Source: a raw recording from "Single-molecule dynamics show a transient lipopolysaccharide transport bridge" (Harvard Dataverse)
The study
The authors film single dye-labelled subunits (LptA, B, C, D or E) of the machine that carries LPS from the inner to the outer membrane, in bacteria inferred to be live Escherichia coli. Other recordings use induced LptC variants or LpxC inhibition.

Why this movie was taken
It is one of several recordings of labelled LptB, the cytoplasmic ATPase of the inner-membrane complex, in untreated cells, collected at a tracking frame rate. Yellow to white: LptB (tag and dye unknown; "6nm" in the file name is not explained). Blue: cell bodies from one inverted phase-contrast still taken about 50 s earlier and repeated in every frame, so it cannot show change and may be offset. TIRF lights only the cell side next to the coverslip. 150 frames, 0.10 s apart, 0 to 15.2 s of a 61 s recording; no stimulus. Spot-rich 30.7 µm crop, 0.080 µm per pixel, smoothed, static background subtracted, fixed contrast, no bleach or drift correction. Spots may vanish by bleaching, blinking or leaving the lit zone; some may be dye on the glass. Brightness and spot counts are not comparable between movies.

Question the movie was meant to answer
Where do labelled LptB molecules appear in untreated cells, and how, if at all, do they move over time?

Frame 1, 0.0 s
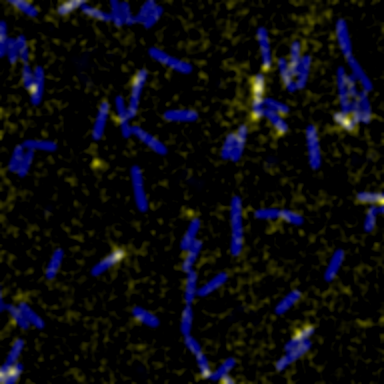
LptB is the engine of the LPS export machine: a dimer of this ATPase docks under LptF and LptG in the inner membrane, and ATP hydrolysis there pushes LPS out of the membrane. From earlier work, LptC and LptA carry the LPS across the periplasm to LptD and LptE, which place it on the cell surface. A complex joined to the outer membrane through this bridge should be nearly immobile, because outer-membrane proteins barely move; an unbridged one should wander in the inner membrane, and undocked cytoplasmic LptB would probably move too fast to form a sharp spot. Tracking LptB can therefore probe how long the machine stays assembled.

In this untreated population, detectable LptB is sparse and uneven. Many rods show no clear spot, which need not mean they lack LptB, since only labelled molecules near the coverslip are seen. One short rod in the crowded group carries an elongated signal along much of its body, probably several molecules or movement during the exposure, while other cells have compact spots near an end. A few spots lie beside or away from cells and may be dye on glass or offset from the earlier cell image. One frame cannot yet separate held from mobile LptB.

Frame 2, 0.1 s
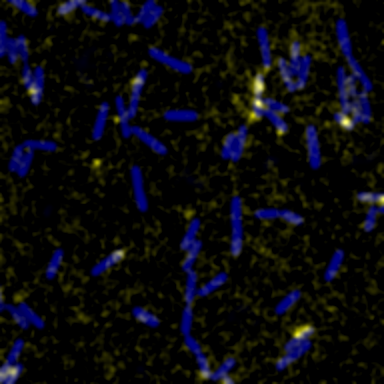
Most of the brighter LptB molecules stay where they were over this tenth of a second, which argues that they are docked at the membrane and not free in the cytoplasm. A cytoplasmic protein of this size typically covers a micrometre or more in that time, yet the compact spots near several cell ends reappear in almost the same place. This does not show that they are bridged to the outer membrane: a complex wandering in the inner membrane might shift only 0.1 to 0.2 µm, which is hard to detect here in one step.

The short rod's elongated signal now has two clearer peaks along the cell, supporting the idea of several molecules, at least some of which may be moving. At the end of the packed group of cells, a two-part patch is now one compact spot; movement, blinking or noise could each explain this. Fainter changes inside other rods are no larger than the background flicker.

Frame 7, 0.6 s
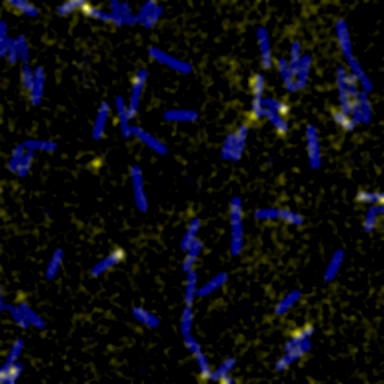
LptB now separates into molecules that stay put, one that slides, and signals that come and go. The LptB at the tip of the isolated rod holds its position for the full half second, long enough for a freely wandering inner-membrane complex to shift about 0.3 µm at a typical rate. That fits a machine held in place, probably by its bridge, although the curved pole could also confine a mobile one. The steady off-cell spot warns that dye on glass looks just as still.

In the short rod, the peak at its base, beside its neighbours, vanishes within about 0.1 s. The two peaks were about 1.4 µm apart, too far for a membrane complex to travel in one step, so they were probably separate molecules, one lost by bleaching, blinking or leaving the lit zone. The other peak shifts about 0.6 µm toward the rod's free end by 0.6 s, passing through intermediate positions, then dims. An unbridged complex wandering in the inner membrane could do this, though a second molecule taking over could look similar. One of the two rods fanning from the short rod's base gains LptB at its tip over the last few frames; LptB may have moved into view or its dye may have recovered.

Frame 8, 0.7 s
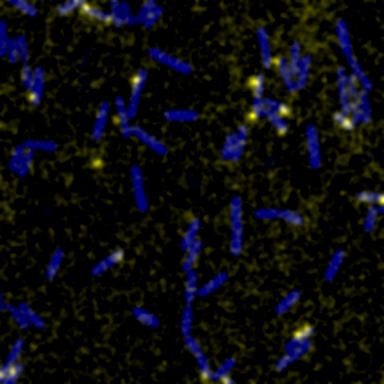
In the crowded group, LptB is being held in place rather than spreading. The four spots around the short rod and its neighbours brighten or sharpen, but each stays within about 0.1 µm of where it was. The brightening probably reflects photon noise or the dye's position in the lit zone, not more LptB arriving. Steps this small fit bridged machines, but one 0.1 s step would also allow slow wandering in the inner membrane. The spots lie off the cell outlines in different directions, so a uniform offset of the earlier cell image cannot explain them all; some may be dye on glass.

LptB signal also appears near one end of a paired rod far from this group, with no clear spot there just before, and another spot sharpens between two cells. Blinking on or entry into the lit zone is likelier than new assembly in 0.1 s. LptB at the isolated rod's tip dims without moving, which could be dye fluctuation and is not evidence of release.

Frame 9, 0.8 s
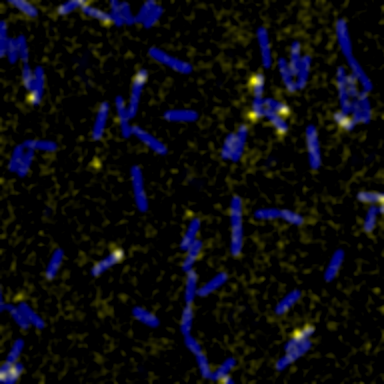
LptB continues to sort into held molecules and short-lived signals. The four spots around the short rod keep their places to within about 0.1 µm, extending their confinement by another step, although those lying off the cell outlines could still be dye on glass. LptB at the isolated rod's tip brightens again at nearly the same place, so its earlier dimming was probably dye fluctuation and not release from the membrane complex.

The spot that had sharpened between two cells is gone, fitting blinking, bleaching or a brief visit to the lit zone better than a stably assembled machine. In a rod left of the crowded group, LptB signal near the upper end dims and its centre shifts by roughly 0.4 µm toward the pole. An unbridged complex wandering in the inner membrane could do this, but the step is large for such a complex, and noise or a second molecule taking over is just as plausible; later frames must show whether it keeps moving.

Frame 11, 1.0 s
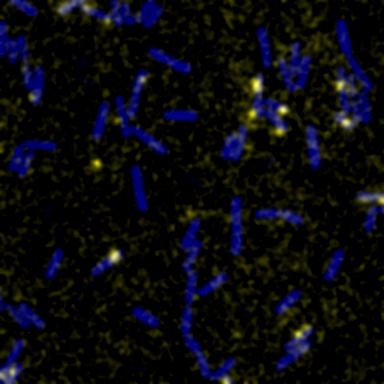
Some LptB that looked held now shows limited movement. LptB at the isolated rod's tip has shifted about 0.3 µm inward along its cell, in two similar steps since 0.8 s. The brightest LptB, at the free end of the short rod, shifts about 0.35 µm inward along its own rod over the same two steps and stretches along it. The off-cell spot scatters by only about 0.05 µm, so localisation noise alone does not explain these shifts. An unbridged complex in the inner membrane could move this far, and loss or gain of a second nearby molecule could shift the centre similarly. The earlier reading of the tip molecule as probably bridged is therefore weaker. The other three spots around the short rod and its neighbours keep their places, though one dims.

In the dense cluster to the right, LptB appears along one edge at 0.9 s and persists at 1.0 s, so entry into the lit zone or dye recovery is likelier than noise. The signal near the upper pole of the rod left of the crowded group keeps fading without clear further travel, fitting bleaching, blinking or loss from the lit zone.

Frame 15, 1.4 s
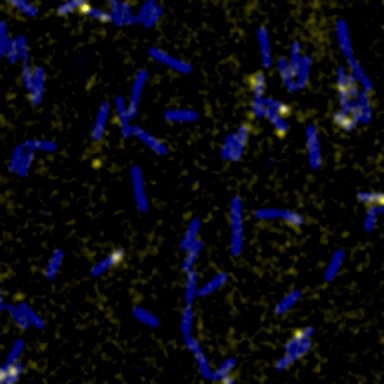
LptB molecules in the crowded group now differ in how steadily they shine, more than in how far they travel. The spot at the short rod's base stays compact through 1.1 s, then drops within one frame to a faint remnant at the same place without first spreading or moving. That fits bleaching or blinking of a dye better than release of the ATPase, and the spot could have been on glass. LptB at the tips of the two fanning rods barely moves: one stays bright, the other dims from 1.1 s and is strong again by 1.4 s within about 0.1 µm, as a held molecule with a fluctuating dye would.

The brightest LptB, at the short rod's free end, loses its stretched shape as its centre jumps back about 0.4 µm between 1.1 and 1.2 s, then holds there and dims. Loss of one of two neighbouring molecules explains this as well as movement does. LptB at the isolated rod's tip drifts back outward about 0.2 µm, several times the scatter of the still off-cell spot, so it probably moves within a confined patch at the pole. In the uppermost group, LptB beside a junction between cells, seen on and off since 0.5 s, brightens steadily to 1.4 s.

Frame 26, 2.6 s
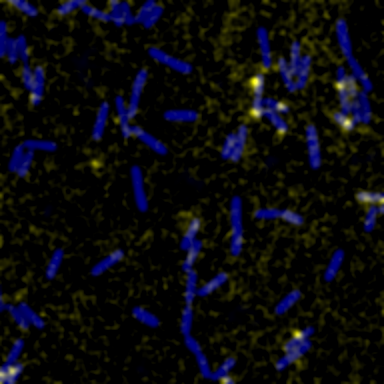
LptB in the crowded group remains largely confined while individual dyes switch on and off. The brightest LptB, at the short rod's free end, strengthens by 1.6 s and, after brief excursions of up to about 0.3 µm, settles by 2.0 s and stays within about 0.1 µm to 2.6 s. Free wandering at the rate assumed earlier would carry it about 0.3 µm in that time, which favours a held, probably bridged machine, though polar confinement or dye on glass could look alike. LptB at the tip of one fanning rod is as still as the off-cell spot, while its partner at the other tip keeps its place to 2.3 s and then shifts about 0.35 µm. LptB at the short rod's base, faint at about 1.8 s, strengthens by 2.2 s in nearly the same place: the same dye probably blinked, although a second molecule could have arrived.

LptB at the isolated rod's tip is still compact at 1.8 s and lost by 2.0 s, with only a weak haze along the cell. Without a visible path away, bleaching, blinking or leaving the lit zone is likelier than observed release. The junction signal in the uppermost group is gone by 1.6 s.

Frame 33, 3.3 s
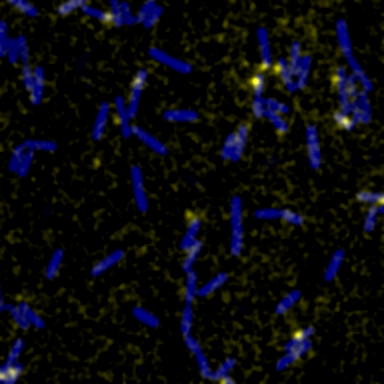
The machine now shows its best candidate for a mobile LptB. At one edge of the dense cluster right of the crowded group, a compact signal shifts in small steps along the cells, about 0.6 µm in 0.7 s. That is plausible for an unbridged complex wandering in the inner membrane and far too slow for free cytoplasmic ATPase, though overlapping molecules changing brightness could also move the apparent centre.

Meanwhile the brightest LptB, at the short rod's free end, stays within about 0.1 µm throughout. LptB at the tip of one fanning rod is equally still and has been visible almost without break since 0.0 s; it only flickers here. Its partner at the other tip disappears by 3.0 s. LptB at the short rod's base slips about 0.5 µm across toward the fanning rods while dimming and is gone by 3.1 s, so it may have been mobile before its dye was lost. The off-cell spot also dims and flickers, so these losses need no release from the machine.

LptB appears at the tip of the rod above by 3.2 s, then another spot about 1 µm away beside a neighbouring cell cluster at 3.3 s. Both are visible together, so they are probably separate molecules.

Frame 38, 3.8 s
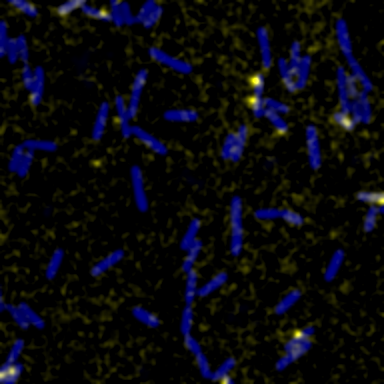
LptB at the junction end of a rod in the uppermost group now offers another mobile candidate. Its compact signal slips along that rod by about 0.4 µm in 0.5 s, mostly after 3.5 s and without an obvious jump. That pace suits an unbridged complex wandering in the inner membrane, though fading of one of two overlapping molecules could shift the centre similarly.

In the crowded group, the brightest LptB stays within about 0.1 µm. A second spot appears at 3.5 s beside the middle of the short rod and is strong by 3.8 s. It lies about 1 µm from the site at the rod's base where LptB had been, farther than a wandering complex would usually travel in the 0.4 s gap, so it is probably a different molecule, though dye on glass remains possible. LptB at the fanning rod's tip keeps its place.

LptB at the tip of the rod above dims, recovers at 3.7 s and is gone by 3.8 s. The spot beside the neighbouring cluster and the one along the dense cluster's edge, probably the earlier mobile candidate, vanish by 3.5 s with no visible path away, so their tracks end without showing release.

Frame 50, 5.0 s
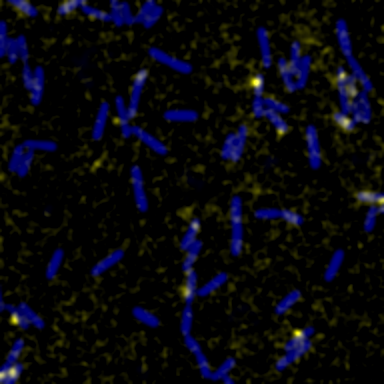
LptB in the crowded group still looks anchored. The brightest molecule keeps within about 0.15 µm for another 1.2 s, and LptB at the upper end of the lower-right cluster, at the lower end of the dense cluster and at the tip of one fanning rod is equally steady, each in sight almost without break since 0.0 s. Free inner-membrane wandering would typically exceed 0.4 µm in 1.2 s, so bridged machines remain the best explanation, with polar confinement or dye on glass still possible.

LptB beside the middle of the short rod, strong at 3.8 s, is gone by 4.0 s without leaving a path, as expected for a dye that bleaches or blinks. The mobile candidate in the uppermost group fades by 4.2 s, ending its track without visible release.

By 5.0 s, LptB appears in a lower-left cell pair, along the central chain and in the dense cluster's upper part. These scattered arrivals probably reflect dye recovery or entry into the lit zone; their mobility cannot yet be judged.

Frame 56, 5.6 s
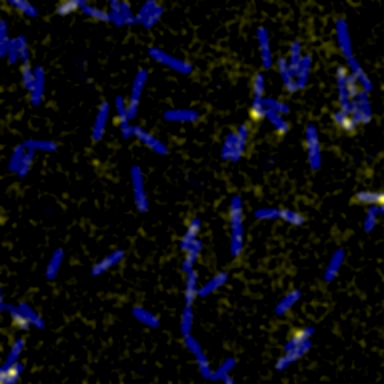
The brightest LptB in the crowded group goes dark here without showing release. That molecule keeps its place at its rod's end through 5.2 s, dims there at 5.3 s and is lost by 5.4 s, as another spot emerges about 2.6 µm away near the opposite end and strengthens. Travel that fast is implausible for an inner-membrane complex. Release and rebinding through the cytoplasm could in principle cover the distance, but bleaching or blinking of one dye and recovery of another is likelier, because the new signal occupies the site at the short rod's base where LptB was seen before about 3 s.

In a rod far left of this group, a weaker LptB signal slips inward from the pole by roughly 0.6 µm, then fades by 5.5 s, a tentative unbridged candidate. LptB in the lower-left cell pair shifts back and forth by up to about 0.5 µm, another. By contrast, LptB in the lower-right cluster flickers but stays within about 0.1 µm. The central-chain signal fades near its site.

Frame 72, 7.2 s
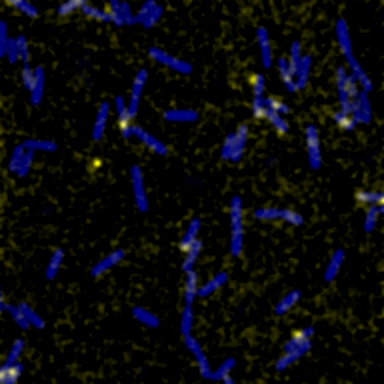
LptB at the short rod's free end had only gone dark: it reappears by 5.9 s within about 0.2 µm of its old place and stays there to 7.2 s. A blinking dye on an anchored, probably bridged machine explains this more simply than replacement. LptB at the short rod's base likewise goes dark by 6.1 s, recovers, and is strong again at 6.7 s, while LptB in the lower-right cluster and at one fanning rod's tip barely moves.

Elsewhere LptB is less fixed. At the junction of rods left of centre, a weak signal that had kept its place since 0.0 s brightens at about 6.0 s, then shifts about 0.5 µm across the junction by 7.0 s and stays there. A second molecule could have taken over while the signal was weak, so this is only a candidate for a machine coming loose. In the upper central chain, LptB shifts about 0.9 µm between 6.8 and 7.2 s in successive steps, while a separate molecule is visible lower in the chain. From 7.0 s, LptB in the other fanning rod shifts about 0.7 µm along it in 0.2 s. Both are quick even for an unbridged complex, so a handover remains possible.

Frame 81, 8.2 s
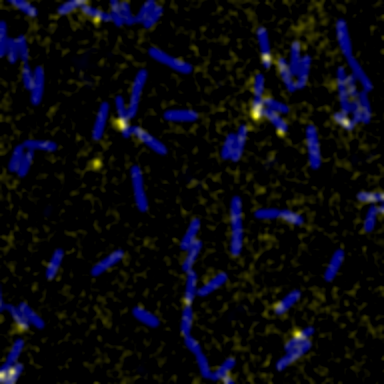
LptB in one of the fanning rods is now the fastest mobile candidate so far. Its signal continues inward along the rod through 7.3, 7.4 and 7.5 s in steps of about 0.2 to 0.4 µm, about 1.2 µm in all since 7.0 s, and reaches the side of the short rod before fading. It appears at each intermediate position as a compact spot, which argues against a simple handover between two molecules; an unbridged complex in the inner membrane fits, though this is quicker than the rate assumed earlier. Around it, LptB looks held. The molecule at the short rod's free end stays put through 7.9 s, then dims and is lost by 8.2 s, LptB at the other fanning rod's tip keeps its place, and LptB at the short rod's base returns and brightens at its usual site.

LptB returns by 7.9 s near the tip of the rod above and stays within about 0.1 µm for 0.3 s. In the uppermost group, LptB visible since 7.5 s is nearly as steady. LptB appears briefly in the rod beside the left junction at 7.8 to 8.1 s.

In the central chain, LptB is lost from the upper part by 7.5 s, as signal flickers about 3 µm away. That lower signal was visible together with the upper one before, so they are separate molecules.

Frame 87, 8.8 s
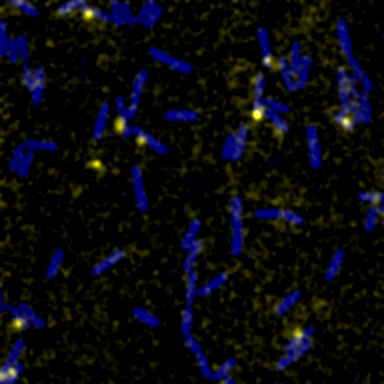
LptB in the uppermost group changes from apparently held to clearly mobile. It barely moves until about 8.3 s, then slips along its rod in steps of about 0.2 to 0.4 µm, ending about 0.8 µm away at 8.8 s while staying compact and bright throughout. An unbridged complex wandering in the inner membrane could travel like this, so its earlier steadiness did not prove a bridge. Loss of a bridge is one possible cause, but a mobile complex can also pause by chance, or two nearby molecules could trade brightness.

LptB at the short rod's base and at the junction left of centre stays within about 0.3 µm, and LptB at the upper end of the lower-right cluster within 0.1 µm, continuing the held pattern. LptB at one fanning rod's tip, in place since 0.0 s, dims there by 8.8 s, more like dye fluctuation than release. By 8.6 s LptB reappears in the rod beside the left junction, about 2 µm from the still-visible junction signal, so it is a separate molecule.

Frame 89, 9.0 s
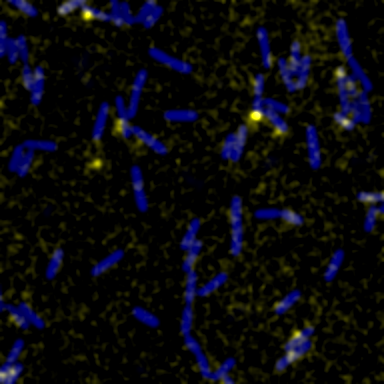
LptB in the uppermost group stops travelling: after its slip of about 0.8 µm it stays bright and within about 0.1 µm to 9.0 s. An unbridged complex that pauses or docks at a bridge could do this, but two steps are too few to tell a pause from ordinary slow wandering. LptB at the short rod's base also keeps its place while brightening. LptB at one fanning rod's tip recovers by 9.0 s about 0.1 to 0.2 µm from its long-held position, so its earlier dimming was a fluctuation and not loss.

At the junction left of centre, the signal splits by 8.9 s into two peaks about 0.6 µm apart, so at least two LptB molecules probably sit there. Other LptB molecules drop out without a visible path. The one in the rod beside that junction is nearly gone by 8.9 s, and the one at the tip of the rod above is lost by 9.0 s. Dye loss or leaving the lit zone explains both more simply than release. In the dense cluster, LptB appears at the upper edge by 8.9 s while the lower molecule, about 4 µm away, is still visible, so they are separate molecules.

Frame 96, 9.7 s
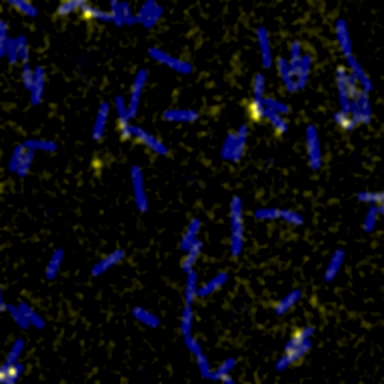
LptB at the site by the short rod's base now shows itself as probably two molecules close together. Its signal stays near its place to 9.5 s, stretches along the short rod at 9.6 s, and resolves at 9.7 s into two peaks roughly 0.7 µm apart. The lower peak keeps nearly the old position, and the upper one lies close to where LptB had appeared at 3.5 to 3.8 s, so a second dye recovering or another LptB entering the lit zone fits better than the first one moving. The blinking at this site may therefore not all come from one dye.

LptB in the uppermost group stays within about 0.1 µm for another 0.7 s after its slip, when free wandering would typically carry it some 0.35 µm. This strengthens the case for a real pause, perhaps re-docking at a bridge, though confinement at the cell junction could also do it.

At the junction left of centre, one of the two LptB molecules holds while the other creeps about 0.7 µm away between 9.3 and 9.7 s, a good mobile candidate. In the lower-right cluster the upper molecule holds while a second, about 1.6 µm away, peaks at 9.4 s and dims.

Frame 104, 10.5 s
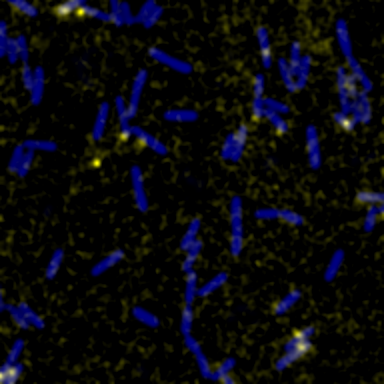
LptB in the uppermost group moves again after a long pause. It holds to 10.2 s, roughly 1.4 s after its earlier slip, scattering by only about 0.03 µm, no more than the off-cell spot, then shifts about 0.6 µm along the group by 10.5 s, compact throughout. Stop-and-go motion would suit a complex that docks and releases, perhaps at a bridge. A pause this still is unlikely by chance for a complex wandering at the assumed rate, but a corralling cell junction or a handover between dyes remains possible.

A second LptB molecule in the lower-right cluster is now mobile as well: it nearly fades at about 9.9 to 10.1 s, then continues along its cell, ending about 0.8 µm from its 9.8 s position.

At the site by the short rod's base, LptB is lost in steps: two peaks persist to 10.2 s, the upper is gone by 10.4 s and the lower dims in place. Stepwise loss supports two molecules and fits dye blinking or bleaching better than coordinated release.

LptB appears inside the rod above and beside the left junction by 10.4 s. The junction molecule that crept earlier now stays near its new place and persists alongside, so the neighbouring one is a separate molecule.

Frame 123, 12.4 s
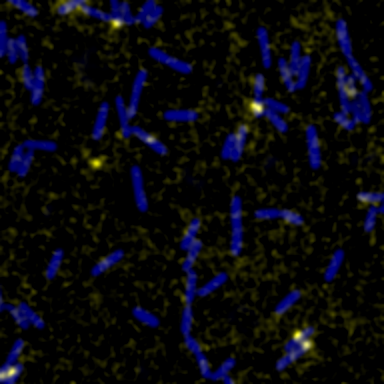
LptB in the lower-right cluster offers the movie's clearest passage from moving to held. The second molecule there shifts another 0.5 µm along its cell, stops about 1 µm from the first by 11.3 s, and then keeps its place to 12.4 s as tightly as the off-cell spot. A wandering complex captured by a bridge would look like this, though a change of dye during its earlier dimming, or a trap at the cell edge, is possible.

Two long-held molecules are lost abruptly in place: the one at a fanning rod's tip by 11.6 s and the dense cluster's lower one at 11.9 s, each after more than 11 s. Such sudden loss of a steady signal fits single dyes bleaching better than release.

Other LptB moves. The signal in the rod above holds loosely to about 11.6 s, then slides about 0.9 µm along the rod by 12.1 s before it is lost. The left-junction molecule returns about 0.6 µm by 11.7 s, and LptB beside it creeps inward about 0.6 µm and pauses. In the uppermost group the old signal fades by 11.4 s; a spot more than 2 µm away at 11.8 s is probably another molecule, and it shifts about 0.7 µm to a junction by 12.1 s. LptB at the short rod's base recovers and spreads along that rod.

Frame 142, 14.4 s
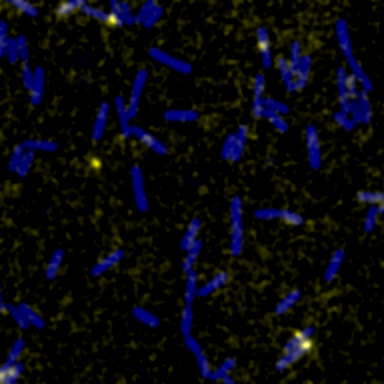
LptB in the lower-right cluster gives the strongest held evidence of this interval. Two molecules about 1 µm apart keep their places for 2 s, when free wandering at the assumed rate would typically carry each about 0.6 µm. They trade brightness (the lower one dims at 13.1 s and is the stronger by 14.4 s) without merging or swapping places, which suits separately anchored, probably bridged machines. For the lower one this makes about 3 s of stillness since it stopped moving. The off-cell spot is just as still, so dye on glass remains possible.

LptB at the short rod's base is lost by 12.8 s and returns only faintly near 13.9 s, fitting blinking or bleaching. The uppermost molecule mostly stays at its junction, ending about 0.4 µm away by 14.4 s, as confined motion might. LptB beside the left junction brightens, drops out and returns faintly, each time within about 0.1 µm of its pause site.

One signal sits at a pole of the rod above the lower-right cluster from 13.1 to 13.8 s. In the rod above the crowded group, LptB appears at the upper end at 13.6 s, goes dark and by 14.3 s lies about 0.8 µm further inward, either a mobile complex or a second molecule.

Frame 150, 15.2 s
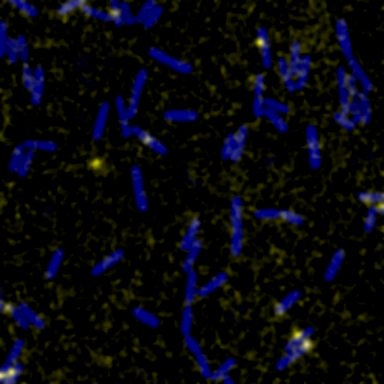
LptB in this last interval still shows both behaviours, held and slowly moving. The two molecules in the lower-right cluster keep their places about 1 µm apart, extending the stillness of the lower one to nearly 4 s since it stopped moving. This favours separately anchored, probably bridged machines, though the still, flickering off-cell spot keeps dye on glass possible.

LptB in the uppermost group shifts about 0.5 µm across its junction, partly by 14.7 s and then in small steps, before dimming. That suits an unbridged complex or one loosely confined there, with a handover between dyes still possible. LptB in the rod above the crowded group almost vanishes at 14.7 s and returns within about 0.3 µm, as a blinking dye would.

LptB reappears by 15.1 s near its pause site beside the left junction and at a pole of the rod above the lower-right cluster. Dye recovery or entry into the lit zone is likelier than new assembly. Over the whole sequence, some tracks switch between moving and holding still, but none directly shows a bridge forming or breaking.

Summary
LptB is the ATPase that powers LPS export from the inner membrane. From earlier work, a complex bridged to the outer membrane should barely move, an unbridged one should wander, and undocked LptB should blur. The compact spots here therefore suggest membrane-docked LptB. Some LptB is held for as long as its dye lasts: one molecule at the upper end of the lower-right cluster keeps within about 0.05 µm from 0.0 to 15.2 s (though not necessarily as one molecule), and those at a fanning rod's tip and in the lower dense cluster hold for more than 11 s, then vanish abruptly. Other LptB moves: about 1.2 µm along a fanning rod at 7.0–7.6 s, and 0.8 µm in the uppermost group at 8.3–8.8 s, followed by a 1.4 s pause and a further shift. A lower-right molecule creeps over 1 µm and then holds from 11.3 s to the end. Most tracks end abruptly, probably through dye loss. No bridge is directly seen forming or breaking.

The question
The movie answers partly. Labelled LptB appears sparsely, often near cell ends and junctions, while many rods show no clear spot. Its motion falls into two groups. Of 40 on-cell tracks lasting at least eight detections, 16 shift less than about 0.17 µm in 0.5 s, several as little as the off-cell spot; the other 24 typically shift about 0.3 µm. The held tracks last longer and make up about 60% of detections. In sister recordings, nearly all labelled LptD is as still as the held group and most labelled LptC is mobile, so LptB shows both behaviours, as a mixture of bridged and unbridged complexes would. Bridging is still inferred from stillness: dye on glass can look held, poles can confine mobile molecules, and neighbouring dyes can mimic movement. The true fractions and the bridge lifetime remain unmeasured, because dyes bleach and the crop was chosen for spots.

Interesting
1. Some LptB switches between moving and holding. In the uppermost group it pauses for 1.4 s within about 0.03 µm between two slips, and in the lower-right cluster it stops and holds for nearly 4 s. Holds this still are unlikely by chance for a complex wandering at 0.04 µm²/s, so docking at a bridge is plausible; confinement or dye handover could also produce them. Confidence is moderate for the switch, low for its cause. Test whether depleting LptA or LptD removes the holds.

2. LptB at the short rod's base repeatedly reappears and resolves into two peaks 0.7 µm apart at 9.7 s; the upper peak lies near a spot seen at 3.5–3.8 s. Blinking dyes on neighbouring machines are likely; exchange of LptB at a fixed site is possible. Confidence is moderate for two molecules, low for exchange. Two-colour LptB labelling and fixed-cell blinking controls would separate these.

3. Held LptB often lies near poles or junctions. In other work, growing E. coli segregate old outer-membrane proteins toward the poles (PMC9242858), so these sites might mark bridges to old LptD. Confidence is low, because the cell image may be offset and the crop was chosen for spots. Map many tracks onto simultaneous cell outlines with pulse-labelled LptD and an untagged, dye-treated control.

